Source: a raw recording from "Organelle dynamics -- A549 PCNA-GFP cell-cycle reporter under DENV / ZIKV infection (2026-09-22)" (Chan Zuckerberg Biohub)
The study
Live A549 human lung adenocarcinoma cells, endogenously tagged with PCNA-GFP, were left uninfected or infected with Dengue or Zika virus at MOI 5 (70,000 cells seeded per well) and imaged in 3D every 30 min on the mantis label-free and light-sheet microscope. The collection pairs label-free images with a cell-cycle reporter across the three conditions, 28 fields each.

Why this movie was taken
It is one field of the Zika virus well (C4), not selected for what it shows. Left panel: PCNA fluorescence in white; PCNA marks DNA replication foci in S phase. Right panel: label-free phase of the same field, one plane. No channel reports which cells are infected. 91 frames, from 3 h to 48 h after infection; 0.227 µm per pixel. Fluorescence is a projection that may not span the cells' whole depth, reduced in size and shown at gamma 0.55 with fixed contrast; the brightest parts can saturate. Bleaching, drift and focus are not corrected. Fields of one well can overlap, so they are not independent replicates. Machine-predicted nucleus and membrane channels are not shown.

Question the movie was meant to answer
How do the PCNA signal and the label-free appearance of cells in a Zika-exposed well behave between 3 and 48 h after infection, and does anything differ from the uninfected and Dengue wells?

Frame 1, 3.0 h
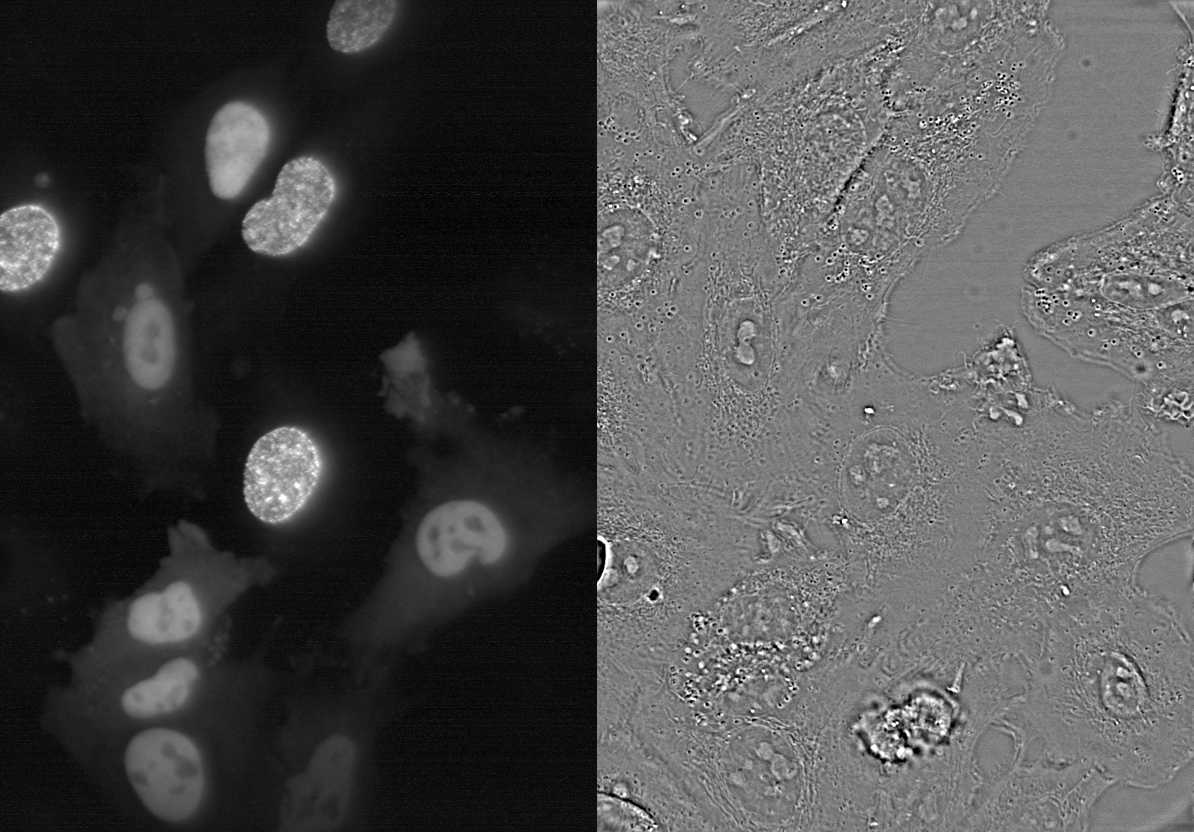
These A549 lung carcinoma cells carry GFP on their own PCNA, the ring-shaped clamp that holds DNA polymerases on the template, so the tag follows each cell's replication machinery. In S phase PCNA gathers at replication sites as foci, whose pattern shifts from many fine spots to fewer, larger ones as replication moves into late-replicating chromatin; in G1 and G2 it is diffuse in the nucleus and excluded from nucleoli. Zika, an RNA virus, replicates on remodelled ER membranes in the cytoplasm, and the experiment asks whether infection disturbs cycling, cell shape or survival.

At 3 h the population is unsynchronised. Four nuclei are copying DNA, their PCNA densely punctate; the central one also has coarser clusters, so it is probably further into S. Other nuclei hold smooth PCNA with dark nucleolar gaps, which fits G1 or G2, and several have a faint cytoplasmic pool. Some cells with clear nuclei in phase show almost no PCNA, perhaps because they are quiescent or express little tagged protein.

Most cells are spread flat with distinct nucleoli, and some hold clusters of granules or droplets. One rounded, rough clump near the lower edge could be dividing, loosely attached or dead; so early, it cannot be blamed on virus.

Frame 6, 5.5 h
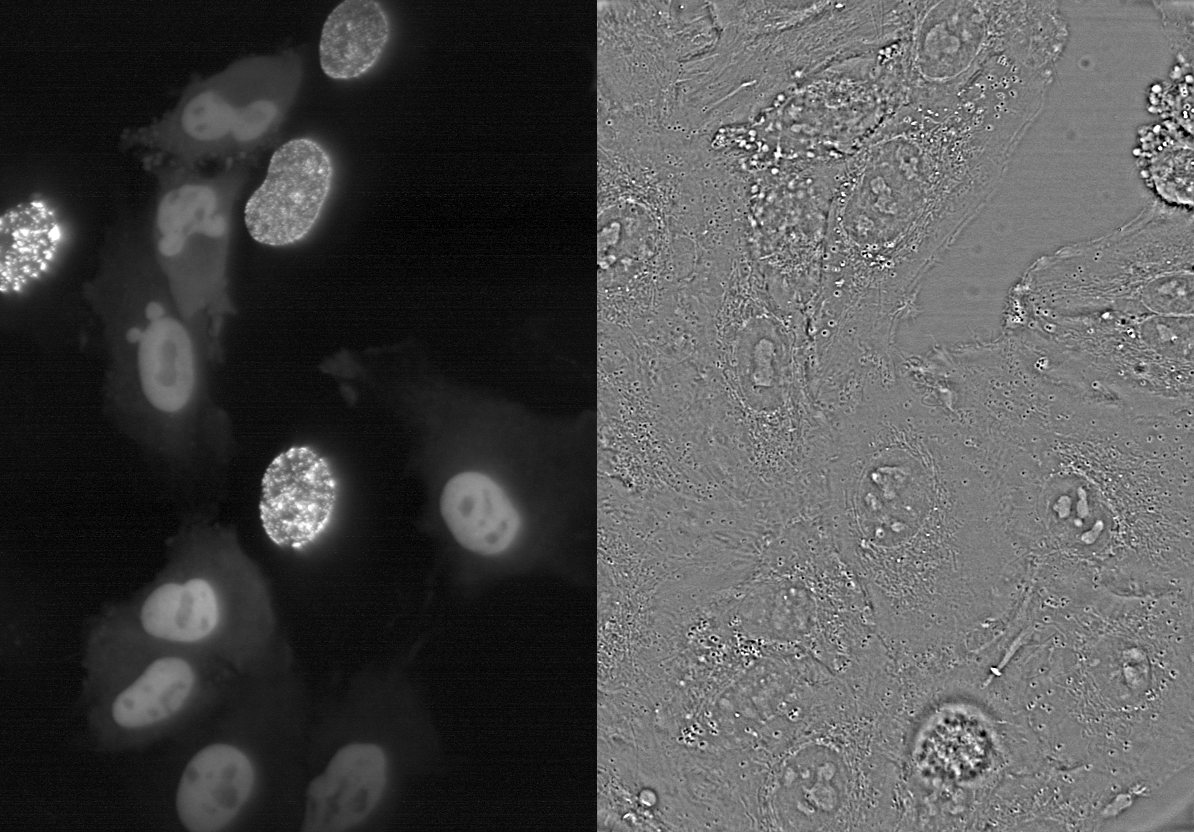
One cell completes mitosis while two others advance through S phase. The brightest smooth nucleus, next to the kidney-shaped one, was evidently in late G2 or prophase. Half an hour later the cell had rounded and pinched into two lobes with PCNA dim and diffuse, as expected once the nuclear envelope opens. By 4 h two daughters were rebuilding nuclei and re-importing PCNA, and they then flattened, their nuclei irregular and much PCNA still cytoplasmic. Their granules resemble those of the lower pair, which also spread out, so that pair probably divided recently too. The granules therefore look post-mitotic rather than viral.

The central and left-edge nuclei now carry fewer, coarser, brighter foci, consistent with replication moving into late-replicating chromatin. The kidney-shaped and uppermost nuclei keep fine foci, so are probably earlier in S.

A low-PCNA cell beside the gap rounded, then became lobed and blebbed; division or death are both possible. The rough clump resolved into two round bodies, one of which leaves the focal plane or drifts off. The other stays round and granular without PCNA signal, so it could be dividing, loosely attached or dying. Nothing here is specific to Zika.

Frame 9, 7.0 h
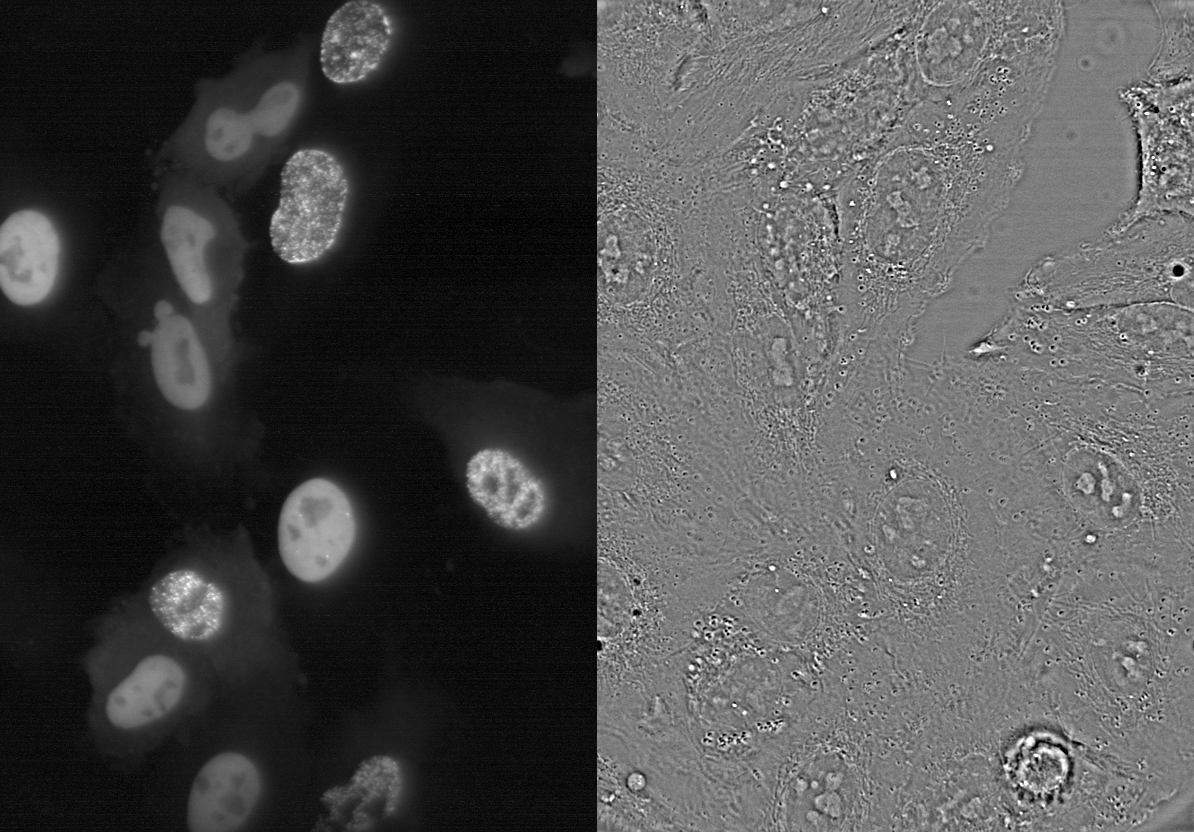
Both ends of S phase now show clearly. The left-edge and central cells finish replicating: their coarse late foci thin out as a diffuse pool reappears, then PCNA becomes smooth by 6.5 h and 7 h respectively, with only tiny spots left in the central nucleus. This fits clamps being unloaded on entry to G2. Three other cells go the opposite way, from smooth PCNA to many fine foci: first the nucleus right of centre, then the bottom-edge one, then the upper member of the lower pair. They were therefore in G1, and all three had a faint cytoplasmic PCNA pool, unlike the two entering G2.

The granular lower pair can still have divided shortly before filming, because S entry at 7 h in one member leaves at least four hours of G1. The mitotic daughters keep spreading, their PCNA still smooth, as in early G1. The blebbed cell beside the gap has re-spread, favouring division over death. The rounded PCNA-negative body near the bottom edge stays round, so whether it is dividing or dying is still open. Any infection has not visibly blocked S entry or exit in these cells.

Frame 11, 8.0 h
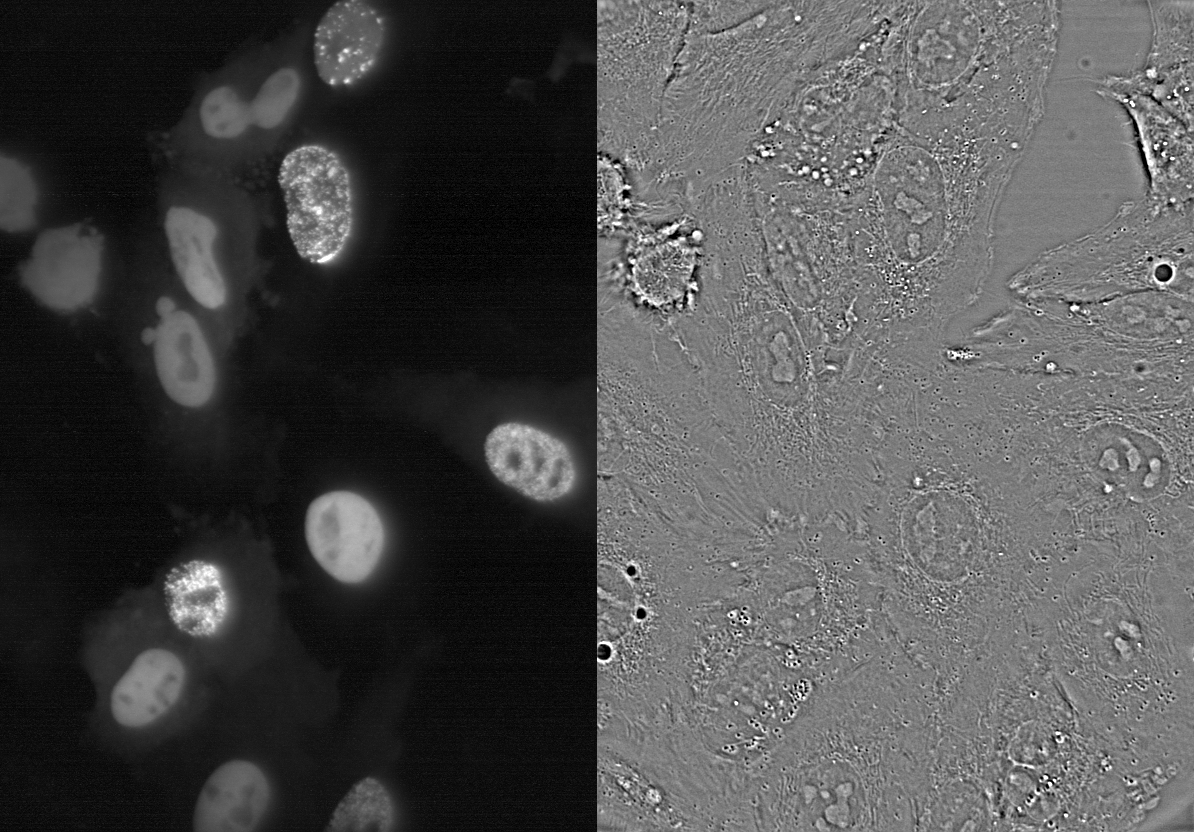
The left-edge cell enters and largely completes mitosis. Its smooth nuclear PCNA has spread through the whole cell by 7.5 h, when the cell is still broad, meaning the nuclear envelope has opened and released the protein. By 8 h two rounded bodies with blebbed edges, each with dim diffuse PCNA, fit daughters finishing division. Their PCNA became smooth only about an hour before envelope breakdown, so visible G2 was short, with no sign of a G2 arrest.

The uppermost nucleus moves into late S, its many fine foci replaced by fewer bright ones over a rising diffuse pool. The kidney-shaped nucleus is becoming coarser too, with a bright patch at its edge, probably late-replicating peripheral heterochromatin. The central nucleus has lost its last spots, as in G2.

The rounded PCNA-negative body near the bottom edge flattens by 8 h and shows two nuclei, so it was alive. It probably divided after staying round for about four hours, although a binucleate cell that attached late would look the same.

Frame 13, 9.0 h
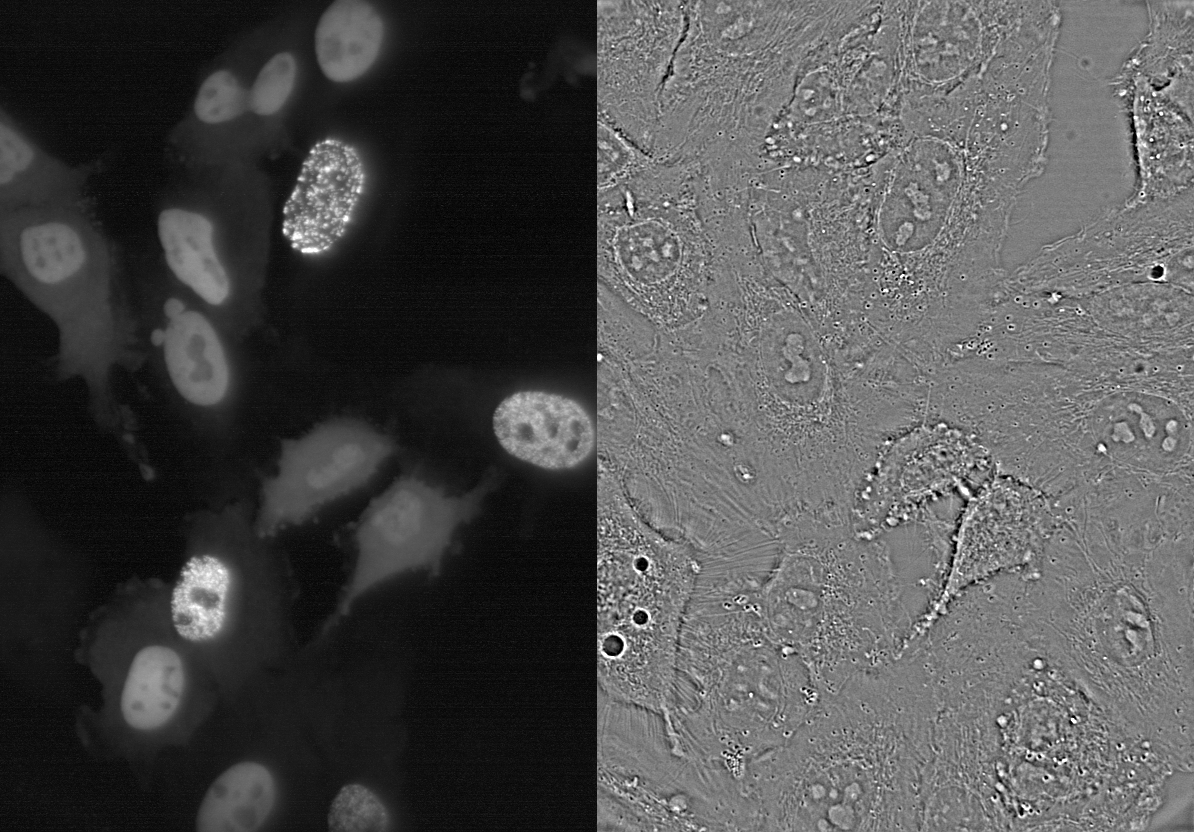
The central cell divides, going from an intact nucleus to two daughters within an hour. By 8.5 h it has rounded up on radiating retraction fibres and released PCNA throughout the cell, except for a faint darker band that is probably the metaphase chromosome plate. By 9 h its daughters are spreading, with PCNA only slightly concentrated in their new nuclei. PCNA had become smooth only 1 to 1.5 h before envelope breakdown, so this is a second short visible G2.

The left-edge daughters are about half an hour to an hour ahead. Their PCNA becomes clearly nuclear, nucleolar gaps reappear and the cells flatten, although much PCNA remains cytoplasmic.

The uppermost nucleus loses its late foci and becomes smooth by 8.5 h, which fits entry to G2. The kidney-shaped nucleus resolves into coarser, separate foci, many along its edge, as expected in mid-to-late S. The nucleus right of centre enlarges but keeps fine foci, so is still early in S. Cycling shows no visible block.

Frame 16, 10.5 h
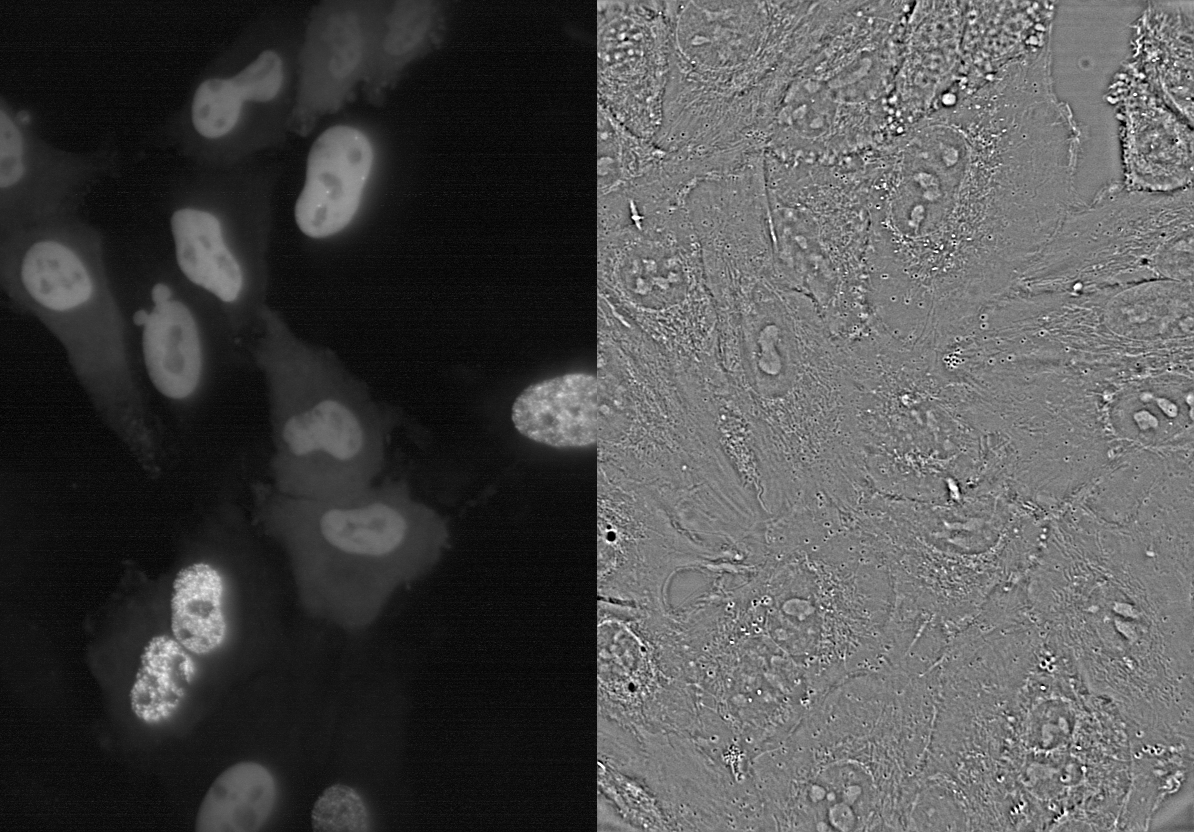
Three cells pass successive checkpoints of the cycle without visible delay. The uppermost cell divides: its envelope has opened by 9.5 h, releasing PCNA into a rounded cell, two rounded daughters follow at 10 h, and by 10.5 h they are re-spreading with dim nuclei re-forming. Smooth PCNA lasted about an hour, a third short visible G2. The kidney-shaped nucleus finishes late S: its foci become sparse by 10 h, then almost all clamps join the diffuse pool half an hour later.

The lower member of the lower pair enters S, going from smooth PCNA to bright foci between 9.5 and 10 h, about three hours after its neighbour. That asynchrony argues against two nuclei sharing one cytoplasm, since such nuclei usually start replication together.

The central daughters flatten and their nuclei enlarge as cytoplasmic PCNA falls, probably through continued import and thinning of the cell. A low-PCNA cell with large vacuole-like bodies pulls in on retraction fibres at the left edge at 9 to 9.5 h, then is flat again with a clear nucleus by 10.5 h. That quick recovery favours division over death, though its daughters are partly out of view.

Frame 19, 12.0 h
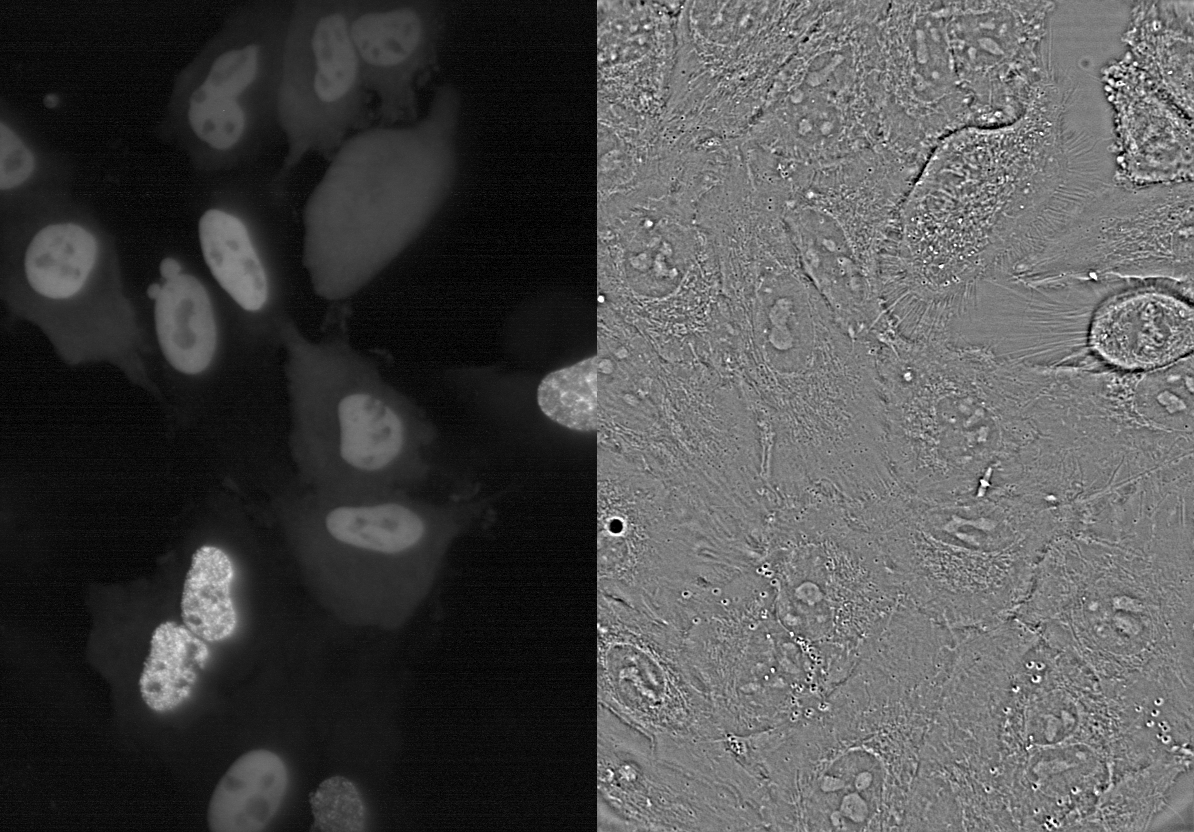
The kidney-shaped cell goes from the last of S phase into mitosis. Its few remaining foci disappear between 10.5 and 11.5 h while the nucleus stays intact. By 12 h its envelope has opened, and PCNA fills the whole cell at a lower concentration as the cell pulls inward, leaving retraction fibres on the substrate. Smooth PCNA lasted roughly an hour, so this is a fourth short visible G2.

A very low-PCNA neighbour at the right edge also rounds up on retraction fibres between 11.5 and 12 h. The irregular material inside it is probably condensed chromosomes, though phase alone cannot prove mitosis. If it is dividing, its faint signal reflects low tagged PCNA rather than the quiescence I first suggested.

The uppermost daughters rebuild nuclei with clear nucleolar gaps, and one central daughter's lobed nucleus rounds out; both pairs keep cytoplasmic PCNA without foci, as in early G1. The lower pair continues replicating. No cycle block is visible yet.

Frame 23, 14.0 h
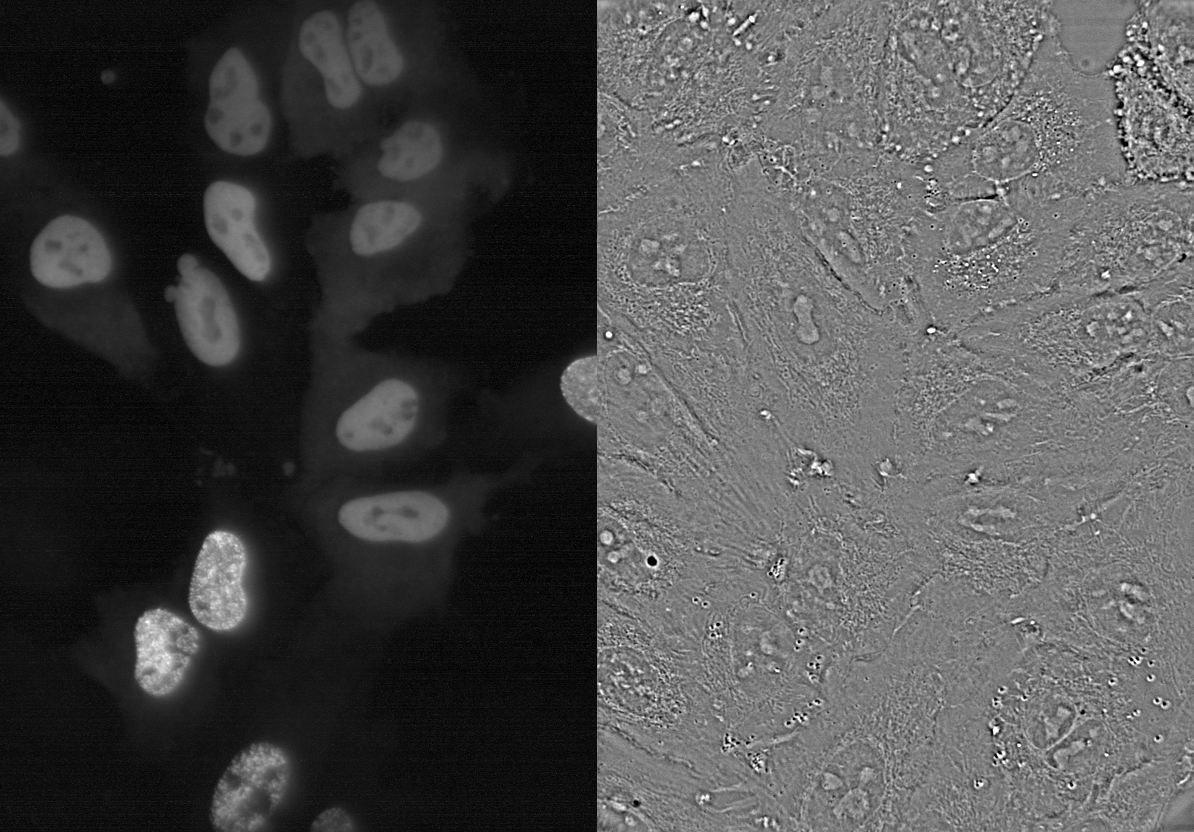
The kidney-shaped cell completes division, and its daughters begin G1. By 12.5 h it has split into two rounded bodies with diffuse PCNA. By 13 h their re-formed nuclei concentrate PCNA, and by 14 h nucleolar gaps are clear while the cells spread and cytoplasmic PCNA falls. Granules crowd both daughters as they flatten, again linking this appearance to mitotic exit rather than specifically to virus.

The low-PCNA cell at the right edge also becomes two lobes, then re-spreads as flat cells with nucleoli. This strongly supports division, and so weakens the idea that low PCNA means quiescence.

The larger bottom-edge nucleus enters S between 13 and 13.5 h: its smooth PCNA is redistributed into bright foci, as expected when clamps load at newly active replication sites. The lower pair keeps replicating, its nuclei moving apart, while the central and uppermost daughters remain without foci, as in G1. Cell-cycle entry and division continue, although the infection status of these cells is unknown.

